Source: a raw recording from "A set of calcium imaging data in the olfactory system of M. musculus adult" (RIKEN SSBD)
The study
In vivo two-photon GCaMP imaging (variant not recorded) of the adult mouse olfactory system, comparing activity under different nasal airflow and with odors at several dilutions. This file is from olfactory bulb mitral/tufted cells, inferred to be their dendrites in glomeruli.

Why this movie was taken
It is one of a mixture series pairing periodic or continuous airflow with two valeraldehyde/amyl acetate mixtures. Here the label is read as 'VALaa' 1:100000 (proportions unknown) with periodic airflow, one artificial sniff per 0.6 s (inferred). Both panels show the same 509 x 24 µm strip, 0.66 µm per pixel, enlarged 3x. Top, gray: GCaMP fluorescence (brighter when calcium rises), fixed contrast, lightly smoothed. Bottom: dF/F against the 41-46 s mean, 4 µm blur: black no change, red +30%, yellow +80%, white +150% or more, blue -25%, cyan -50%. 188 frames, 0.106 s apart, each the mean of 3 scans, cover 41.0-60.8 s of a 315 s recording. Odor times are not recorded; the first of six presentations is inferred at about 48 s from sampled trials. No motion or bleaching correction; detector offset not subtracted. It was not chosen for its content and may be uneventful.

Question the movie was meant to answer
Does fluorescence in the strip change with the sniff cycle or around the inferred odor time, and if so where, when and in which direction?

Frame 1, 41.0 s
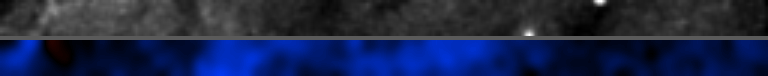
The tissue is the surface of a mouse olfactory bulb, where mitral and tufted cells probably send their apical dendrites into glomeruli. In each glomerulus, sensory axons carrying the same odorant receptor release glutamate onto these dendrites. Depolarisation then admits calcium, which GCaMP reports, while periglomerular and other interneurons restrain both the axon terminals and the dendrites. In the nose, many sensory neurons respond to airflow as well as odor, so each artificial sniff can deliver a pulse of input even in clean air. The experiment asks whether these dendrites follow the 0.6 s airflow cycle, and how a dilute valeraldehyde/amyl acetate mixture, expected near 48 s, adds to or suppresses that rhythm.

For now, the dendrites are in the presumed pre-odor period, and many hold less calcium than their own 41-46 s average. Two regions, left of centre and in the middle, are about 15-20% down; the neuropil between them is about 10% down, and the leftmost and right regions only about 5%. The low regions are roughly 40-100 µm wide, a size that fits one glomerulus each or perhaps two in the widest (median effective diameter 78 µm, PMC12686850). Since that average spans several sniffs, the dendrites may be in a trough between airflow pulses, or in a slower spontaneous lull; one frame cannot separate these. Nothing here indicates odor-driven activation. The two small, intense spots could be strongly labelled cells or autofluorescent material.

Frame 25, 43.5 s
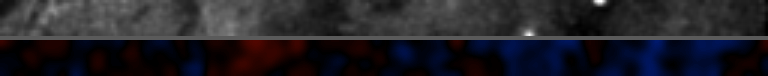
The dendrites are swinging up and down in calcium before the inferred odor, so the low state at 41.0 s now looks like the trough of a fast rhythm, not a slow lull. They crest near 41.3, 41.9, 42.5 and 43.1 s, with troughs at 41.6, 42.2, 42.8 and 43.4 s: one cycle every 0.6 s, as expected for one pulse per artificial sniff. The left-centre and middle regions swing most, from about 15% below average to 10-23% above it. The leftmost and right regions swing about 10% or less either way, apart from a 15% crest on the right at 42.6 s. Two companion recordings with continuous airflow lack this rhythm, which ties it to the periodic airflow.

Probably each airflow pulse excites sensory axons, whose glutamate depolarises the dendrites; calcium then clears and interneuron inhibition may deepen the fall. The right region sometimes crests about one frame after the left-centre one, as at 42.6 s, which could reflect a difference in input latency or inhibition. Sideways movement is far too small to produce the swing, but shifts in depth with airflow or breathing could add to it.

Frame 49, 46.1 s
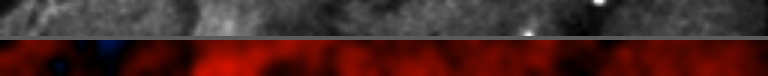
The dendrites keep oscillating in calcium without a visible net build-up, still before the inferred odor. Every 0.6 s they crest, near 43.7, 44.3, 44.9, 45.5 and 46.1 s, and between crests they fall together to about 15-18% below average in the left-centre and middle regions. The crests there reach about 10-20% above average; the left-centre region is at the top of that range now, with its brightest part about 25% up.

The regular cycle fits one calcium pulse per artificial sniff, with rise and fall each lasting about 0.2-0.4 s. That near-symmetry suggests input and clearance both occupy much of the sniff, so GCaMP never settles to a steady resting level between pulses.

The leftmost region usually rises with the rest but is late once: it is still about 5% below average at 44.8 s, when the left-centre and middle are already up, and crests at 45.0 s as they fall. Slower or weaker input on that sniff could explain this. Lateral structures stay put, but depth motion remains possible.

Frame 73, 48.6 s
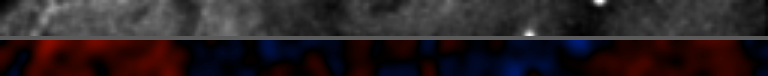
The dendrites continue their 0.6 s calcium oscillation past the inferred odor time, with no odor response yet. They crest near 46.7, 47.3, 47.9 and 48.5 s and fall to troughs at 46.4, 47.0, 47.6 and 48.2 s, where the left-centre and middle regions are about 13-18% below average. Crest heights vary modestly from sniff to sniff: at 47.9-48.0 s the left-centre, middle and right regions reach about 15-19%, among the highest so far. Each artificial sniff probably brings a glutamate pulse of slightly different strength, after which calcium is cleared.

Regions differ in size and timing. The swing is about 15% either way in the left-centre and middle regions, 10% in the right and 6% in the leftmost. The right region tends to trail slightly, by less than one frame on average, and at 48.6 s it and the leftmost are still about 5-7% above average while those between are back at it. Differences in input latency or inhibition could explain this. The poorly labelled gap swings only about 3%, arguing against a uniform brightness artifact, though depth motion remains possible. Odor may be late or too weak here.

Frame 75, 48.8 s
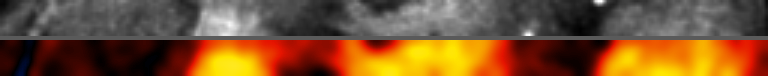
The dendrites in three glomerulus-sized regions now take up a large, sudden calcium load, probably the start of their first odor response. All three were only about 5-10% below average at 48.7 s, falling after an ordinary crest at 48.5 s. One frame later each averaged about 60-65% above, with parts near 80%, roughly three times the highest crest seen before. So steep a rise, shared by separate regions, suggests that odor arriving with one inhalation made many sensory axons release glutamate onto these dendrites nearly at once. It comes when the next airflow upstroke was due.

The leftmost region stays only slightly above average, so its receptor may be poorly matched to this mixture, or its response later or inhibited. The neuropil between active regions rises by about 20%, part of which may be light from the active dendrites beside it. The bright spots hold still, which makes a sideways motion artifact unlikely. An unusually strong airflow-driven or spontaneous burst remains possible until later sniffs are seen.

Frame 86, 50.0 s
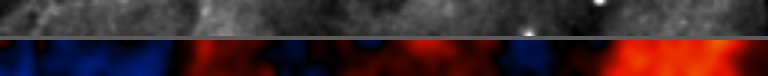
The dendrites in the three responding regions take up two strong calcium loads, so a single chance burst is now unlikely. Calcium peaks at about 49.05 and 49.6 s, at roughly 120% then 105% above average in the left-centre region, 105% then 100% in the middle and 140% then 135% in the right. The spacing, 0.5-0.6 s, matches one airflow cycle. But a companion recording of this mixture under continuous airflow, which lacks the ordinary rhythm, shows two pulses at nearly the same times. The odor may therefore be delivered in pulses, and these peaks alone do not prove that sniffing shaped the response.

The regions differ in how they clear between pulses. At 49.4 s the left-centre and middle ones are down to about 30-37%, less than a third of their peak, whereas the right one holds about 72%, half of its peak. At 50.0 s it alone is clearly raised, by 34%. Its sensory input may last longer, or its inhibition may be weaker. The leftmost region rises at most 18%, little more than the poorly labelled gap, so part of that may be light from active neighbours; it then dips about 7%, as in ordinary troughs.

The deeper trough at 50.0 s and slightly smaller second peak suggest waning drive: odor leaving, adaptation or growing inhibition.

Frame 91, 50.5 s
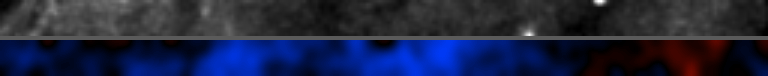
The odor-responsive dendrites have largely lost their strong responses. At 50.2 s, one airflow cycle after the last large peak, the left-centre region reaches only about 13% above average and the middle about 6%, then both fall to about 16% below by 50.5 s. The right region adds only a small bump at 50.2 s, from 25 to 30%, while draining from 34% to about 4%. This supports waning drive. The bump suggests that its airflow input continues on top of the lingering calcium.

The leftmost region climbs from its trough to about 12% above average at 50.3 s, one frame after its neighbours, then falls again. So airflow probably still delivers input, and the loss is specific to the regions that had responded. Odor leaving would remove their extra drive. Because the middle region's pulse is weaker than any of its pre-odor crests, receptor adaptation, depressed glutamate release or lingering inhibition may contribute too. The dip at 50.5 s equals ordinary troughs, so it is not by itself evidence of inhibition.

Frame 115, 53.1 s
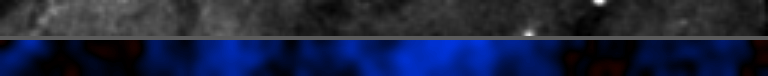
The dendrites that responded most selectively, in the left-centre and middle regions, now carry less calcium than before the odor and pulse more weakly with the airflow. From 50.6 to 52.4 s their average sits about 10-12% below the pre-odor mean. Their crests, at 50.85, 51.5 and 52.1 s, only return to between 4% below and average, and their troughs are slightly deeper, near 20%. The airflow swing shrinks by about a third, then begins to recover: at 52.65 s the left-centre crest is 4% and the middle 2% above average, although the following trough is again about 21% below.

The right region does not show this. It clears its lingering calcium and crests about 15-17% above average at 51.5 and 52.1 s, as high as before odor. The leftmost keeps pulsing to about 7-14% through 52.1 s, so airflow input persists and bleaching is unlikely. A region-specific undershoot therefore follows the response, and a drop of similar sign recurs in the companion recordings, with or without sniff pulses. Lingering inhibition, receptor adaptation or depressed glutamate release could cause it by cutting both tonic and airflow-driven calcium; light absorption by increased local blood flow is another possibility.

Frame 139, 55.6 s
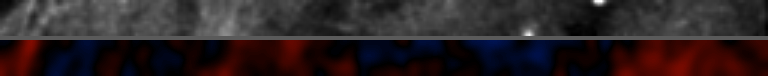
The dendrites keep cycling with the airflow every 0.6 s and show no second odor response. Crests fall near 53.3, 53.9, 54.5, 55.1 and 55.6 s. In the left-centre region the airflow swing has regained most of its pre-odor size, from troughs about 18-21% below average to crests of 3-10%. The whole cycle nevertheless remains about 6-7% lower than before odor, so input pulses have recovered better than resting calcium.

The middle region behaves similarly, with a slightly smaller swing and crests between average and 7% above. Lasting inhibition or depressed sensory input could hold these two regions down. The right region crests at about 5-10%, and its average has fallen only about 2%.

The leftmost region follows the same sniffs with variable timing. It crests at about 16% at 53.2 s while the left-centre is only 3% up, has recovered to 3% above average at 54.2 s while the left-centre is still in its trough, but outlasts it at 55.2 s. Variable input or local inhibition is more likely than a fixed delay. Uniform bleaching or depth motion would not easily produce these opposing changes.

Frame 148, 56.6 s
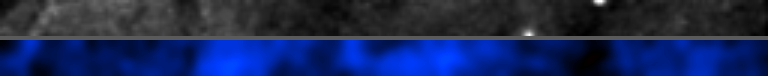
The dendrites complete another full cycle of calcium rise and fall in about 0.6 s, keeping the rhythm at one pulse per artificial sniff. From slightly above average at 55.6-55.7 s, the left-centre and middle regions drain to about 17-19% below by 55.9 s. Nearly the whole strip then rises to about 3-10% above average by 56.2 s, and is low again by 56.5-56.6 s. Climb and fall each take about 0.3 s, as expected if a spread-out glutamate pulse is followed by similarly quick clearance.

The middle region does reach slightly above average at 56.2 s, so its airflow input persists; its low crest belongs to a cycle that is shifted down as a whole. The leftmost region stays near average while its neighbours trough at 55.9 s, suggesting later or longer input on this sniff. The 56.6 s trough is slightly deeper, about 22% in the left-centre region; depth motion could contribute. No second odor response appears.

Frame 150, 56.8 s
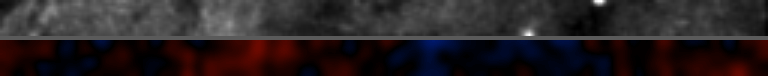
The dendrites take up calcium with the next artificial sniff, 0.6 s after the 56.2 s high, so the rhythm repeats on schedule. The probable cause is airflow exciting sensory axons, whose glutamate depolarises the dendrites faster than calcium is cleared. The left-centre region climbs from about 22% below average to about 6% above it in 0.2 s, more than half of it by 56.7 s, and the right region also ends slightly above average, by about 3%.

The middle region starts from a similar trough, about 19% below, but lags a little: it is still 13% down at 56.7 s and only back to average at 56.8 s. Weaker input or stronger local inhibition could explain this, though its crest may not have arrived. The leftmost region rises over the same frames to average, from a shallower dip. The poorly labelled gap barely changes. The rise stays within the ordinary airflow range and shows no new odor response.

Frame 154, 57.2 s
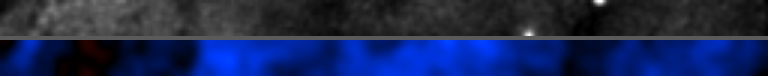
The dendrites clear the calcium from this sniff and reach a trough at 57.2 s, about 0.6 s after the last one, completing another airflow cycle. The regions do so in sequence. The left-centre region crests first, about 6% above average at 56.8 s. The middle reaches only about 3% and the right about 11% at 56.9 s, so the middle's crest had simply not arrived in my last note, though it is still low. By 57.1 s the left-centre and middle regions are about 15-17% below average, and the right follows; at the trough they reach about 20%, 20% and 13% below.

The leftmost region is still rising then: it peaks at only about 6% above average at 57.1 s and dips just below average at 57.2 s. Its rise begins with its neighbours' but peaks about 0.3 s later, so this pulse outlasts theirs. Probably its sensory input is more prolonged or its inhibition weaker on this sniff. Such staggering is hard to explain by depth motion alone. No second odor response appears.

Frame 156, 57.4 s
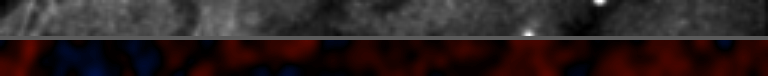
The dendrites take in calcium again with the next artificial sniff, about 0.6 s after the rise at 56.8 s, so the airflow rhythm holds. The left-centre region goes from about 21% below average to roughly 4% above it in 0.2 s. The middle and right regions climb over the same frames to about 3-5% above. This time the middle shows no clear delay, so its lag in the last cycle may not be a fixed property.

The leftmost region barely takes part: it stays about 1-4% below average while its neighbours gain some 20%. Having cleared its previous pulse late, it probably receives weaker or later input on this sniff, and a uniform brightness change could not produce the difference. The strip at its outer edge instead rises with the other regions, to about 7% above average. It may belong to another glomerulus, though slight movement of the streaky structures there could contribute. No new odor response appears.

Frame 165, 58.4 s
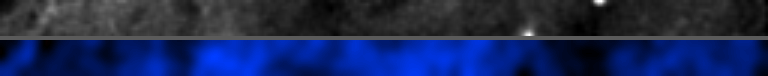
The dendrites pass through another full airflow cycle, with common troughs at 57.7 and 58.4 s, about one artificial sniff apart, and no new odor response. Left-centre and middle regions fall to about 20% below average in both troughs and crest at only 3-5% above at 58.0 s. That is a swing of nearly 25%, not far short of the pre-odor one, so the airflow drive itself is largely intact there; the crests look low because the whole cycle has stayed below its pre-odor level.

The leftmost region is already about 6% above average at 57.9 s, while the middle and right are still 4-6% below, and it stays up through 58.2 s. After its late pulse two sniffs earlier, this one begins early and lasts long, perhaps through prolonged input or weaker inhibition. The right region peaks last, at about 12% up at 58.2 s.

Calcium then falls everywhere within about 0.2 s, quick for GCaMP clearance. Depth motion locked to the sniff could deepen these shared falls, though it would not easily explain the staggered crests.

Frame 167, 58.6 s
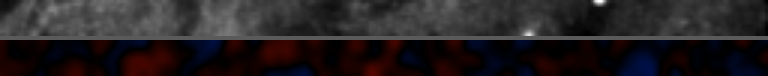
The dendrites take in calcium with the next artificial sniff, climbing out of the shared trough about 0.6 s after the modest crest at 58.0 s, so the airflow rhythm persists. The left-centre region gains fastest at first, from about 21% below average at 58.4 s to 8% below at 58.5 s, and is at average by 58.6 s. The middle region is almost level with it, going from 19% to 10% below and then to just above average. The right region hardly changes in the first frame, from 11% to 9% below, then also returns to average, so its refilling starts slightly later, probably because its input arrives later or is slower to overcome inhibition.

The leftmost region stays about 10% below average at 58.5 s and then rises within one frame to about 2% above, with higher patches. Here it follows its left-centre neighbour, so the early start of its last pulse is not a fixed property. These last differences are too small to interpret individually, and no new odor response appears.

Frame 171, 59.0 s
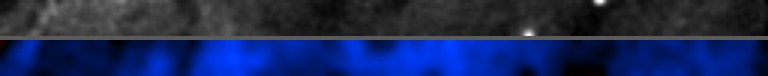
The dendrites finish another airflow cycle, reaching a weak crest at 58.7 s and a common trough at 59.0 s, one artificial sniff after the trough at 58.4 s. Sensory input probably stops outpacing calcium clearance first in the left-centre and middle regions. These crest only about 3-5% above average, are already 5% below it at 58.8 s, and sink to about 20% below. The middle crests as high as the left-centre, so the low level since the odor is shared by these two responders and not confined to the middle.

The right region crests last, still about 6% above average at 58.8 s, then drops 6% below it within one frame and reaches only 12% below at the trough. It has been last to fall in several cycles, so later or longer input, or weaker inhibition, is plausible there. The leftmost region again dips less than its neighbours, to about 9% below. Depth motion could deepen the shared trough, but motion alone would not readily stagger the falls. No new odor response appears.

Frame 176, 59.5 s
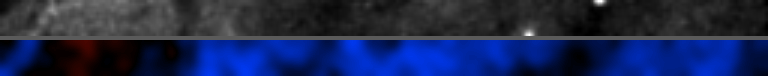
The dendrites run through one more complete airflow cycle, with calcium entering for about 0.2-0.3 s and then clearing about as quickly. The left-centre region leads, from about 21% below average at 59.0 s to 6% above at 59.2 s; the middle reaches only about 3% above by 59.3 s. Both are about 6% below average at 59.4 s and nearly 20% below at 59.5 s, within a frame of one artificial sniff after the last trough.

The leftmost region is out of step: still slightly low at 59.2 s, it peaks about 8% up at 59.4 s, while its neighbours fall, and is still just above average at 59.5 s. Slower input or delayed release from inhibition could explain this; uniform depth motion or bleaching could not. Its outer edge instead rises and falls with the left-centre region, as it does on most sniffs, supporting a separate glomerulus there.

The right region barely reaches average and falls with the others to about 15% below, so the late crest I described there is not fixed. No new odor response appears.

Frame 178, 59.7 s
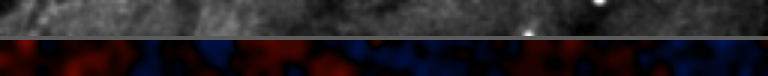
The dendrites start refilling with calcium on the next artificial sniff, about 0.5-0.6 s after the last rise, so airflow-driven input continues. They recover little at first: the left-centre and middle regions are still about 13-14% below average at 59.6 s. Within the next frame they, and the right region, return to just below average, and the flank between the left-centre and middle reaches about 4% above. That step suggests a nearly synchronous glutamate pulse outpacing clearance. The brightest part of the left-centre region stays slightly low, so dendrites there may be slower on this sniff.

The leftmost region clears its late pulse to about 6% below average by 59.6 s, then rises with its neighbours to about 3% above. Its phase therefore varies between sniffs, which weakens the case for fixed slow input. Because nearly the whole strip brightens together, depth motion could contribute, although the poorly labelled gap changes by only about 2%. The rise remains small, with no new odor response.

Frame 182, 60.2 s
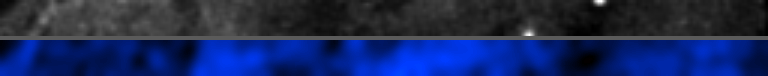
The dendrites complete another airflow cycle, with calcium entry cresting at 59.8 s and clearing to a shared trough by 60.2 s, one artificial sniff after the last. The left-centre region peaks highest, about 14% above average, as high as many crests before the odor, and its brightest part joins in. Those dendrites were therefore about one frame late at 59.7 s, not clearly short of input. The middle crests only about 5% up and the right about 2%.

The left-centre region also holds its calcium longest, still about 6% up at 60.0 s when the middle is at average, probably because its sensory input was stronger this time. Its companion at the outer edge does the same, at 12% and then 8%. The leftmost region is already slightly low then, so its long or late pulse is absent this cycle.

By 60.2 s the left-centre and middle regions are about 20% below average and the right 15%, and the leftmost again dips less. The poorly labelled gap barely changes, though depth motion could deepen the shared fall. No new odor response appears.

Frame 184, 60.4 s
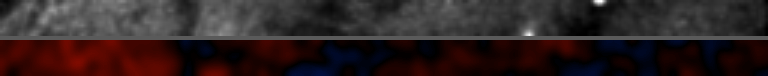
The dendrites take in calcium with another artificial sniff, regaining average levels about 0.6 s after the 59.8 s crest, so airflow probably still drives them. They refill in two steps. By 60.3 s the leftmost region is already near average, while the left-centre, middle and right regions remain about 10% below. One frame later the leftmost reaches about 11% above average and the others sit within about 3% above it.

From trough to now, the leftmost, left-centre and middle regions have each gained roughly 20-23%, the right about 15%. The leftmost therefore stands highest mainly because it began from a shallower trough, and not clearly because its glutamate input was stronger. Part of that contrast arises because the left-centre and middle regions still run about 6-7% below their pre-odor average, whereas the leftmost does not. The left-centre region led several recent rises but does not lead this one, so that lead is not fixed.

The poorly labelled gap barely changes, which argues against a uniform brightness shift, though depth motion could add to the shared rise. The size is ordinary for airflow, with no new odor response.

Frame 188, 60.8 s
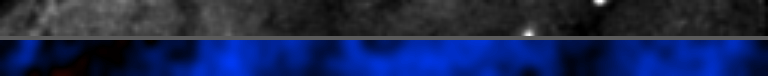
The dendrites finish the movie with one more airflow cycle: calcium crests at 60.5 s, then clears to a common trough at 60.7-60.8 s, about one artificial sniff after the last. The left-centre, middle and right regions crest only about 3-5% above average, are near or slightly below it at 60.6 s and end about 15-19% below. The swing on this sniff, about 20-25%, is ordinary, so the low crests do not mean that little glutamate arrived.

The leftmost region peaks higher, about 12% up, and falls only to 3% below average. Longer input or slower clearance may help, but the left-centre and middle regions have also stayed about 6-7% below their pre-odor level since their response, which widens the contrast. The outer edge drops with the other regions, from 9% above to 8% below, again hinting at a separate glomerulus. Depth motion could deepen the shared fall.

Across the movie, three regions gave one strong, probably odor-driven response of two pulses from about 48.8 s, superimposed on a persistent airflow rhythm. Two of them then carried less calcium than before, and no second response followed.

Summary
Mitral and tufted cells, probably through their dendrites in glomeruli, receive glutamate from sensory axons driven by airflow and odor, while local interneurons restrain them. GCaMP reports the resulting calcium. From 41.0 s the dendrites cycled every 0.60 s, between about 15-18% below and 10-20% above average in the most active regions, probably one pulse per artificial sniff. Between 48.7 and 48.8 s, three glomerulus-sized regions (left-centre, middle and right) rose abruptly. They peaked at about 120, 105 and 140% above average at 49.05 s and nearly as high at 49.6 s, probably because odor added to the airflow input. The leftmost region rose at most 18%. At 50.0 s the right region alone remained strongly raised. From about 50.5 s the left-centre and middle regions fell below their pre-odor level, by 10-12% on average until 52.4 s, with their airflow swing cut by about a third. The swing then largely recovered, but their average stayed about 6-8% low to the end. The airflow rhythm continued to 60.8 s, with crest height and timing varying between regions and sniffs, and no second large response.

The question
Yes for both, with limits on cause. Fluorescence rises and falls every 0.60 s throughout, by about 15% either way in the left-centre and middle regions, 10% in the right, 6% in the leftmost and 3% in the poorly labelled gap. Two companion recordings with continuous airflow lack this rhythm (about 1-3%), so it depends on periodic airflow. Airflow timing is not recorded, and depth motion driven by the airflow could contribute. Near the inferred odor time, three regions increase strongly from 48.8 s, with peaks at 49.05 and 49.6 s. Similar responses appear near the same time in all three companion recordings, which supports odor as the cause. The two peaks also occur under continuous airflow, so pulsed odor delivery may set them and they do not prove sniff locking. After the response, the left-centre and middle regions decrease below their pre-odor level while the leftmost region and the gap do not. This decrease recurs in the companion recordings.

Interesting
1. The right region cleared more slowly. Between the two odor pulses it fell to about 72%, half of its peak, when the other responders fell to less than a third of theirs, and at 50.0 s it was still 34% up. The companion recording with periodic airflow shows the same. Its sensory input may last longer or its inhibition be weaker. I am fairly sure of the difference, but not its cause. Imaging sensory terminals with a glutamate reporter, and local GABA receptor block, could test it.

2. The left-centre and middle regions undershot after the odor response and briefly followed airflow more weakly. Receptor adaptation, depressed release or lingering inhibition could explain this, and increased local blood flow absorbing light could mimic part of it. I am fairly sure of the undershoot and unsure of the mechanism. Sniff-aligned averages over all six presentations, with clean-air controls and a calcium-insensitive fluorophore, would test it.

3. The leftmost region followed airflow but responded little to odor, and its phase and duration varied between sniffs, as at 57.1 and 59.4 s. Its receptor may match this mixture poorly while its axons respond to airflow. I am fairly sure of the contrast, less of the mechanism; some of its small rise during odor may be light from active neighbours. Single odors, varied airflow pressure and motion-corrected imaging could test it.

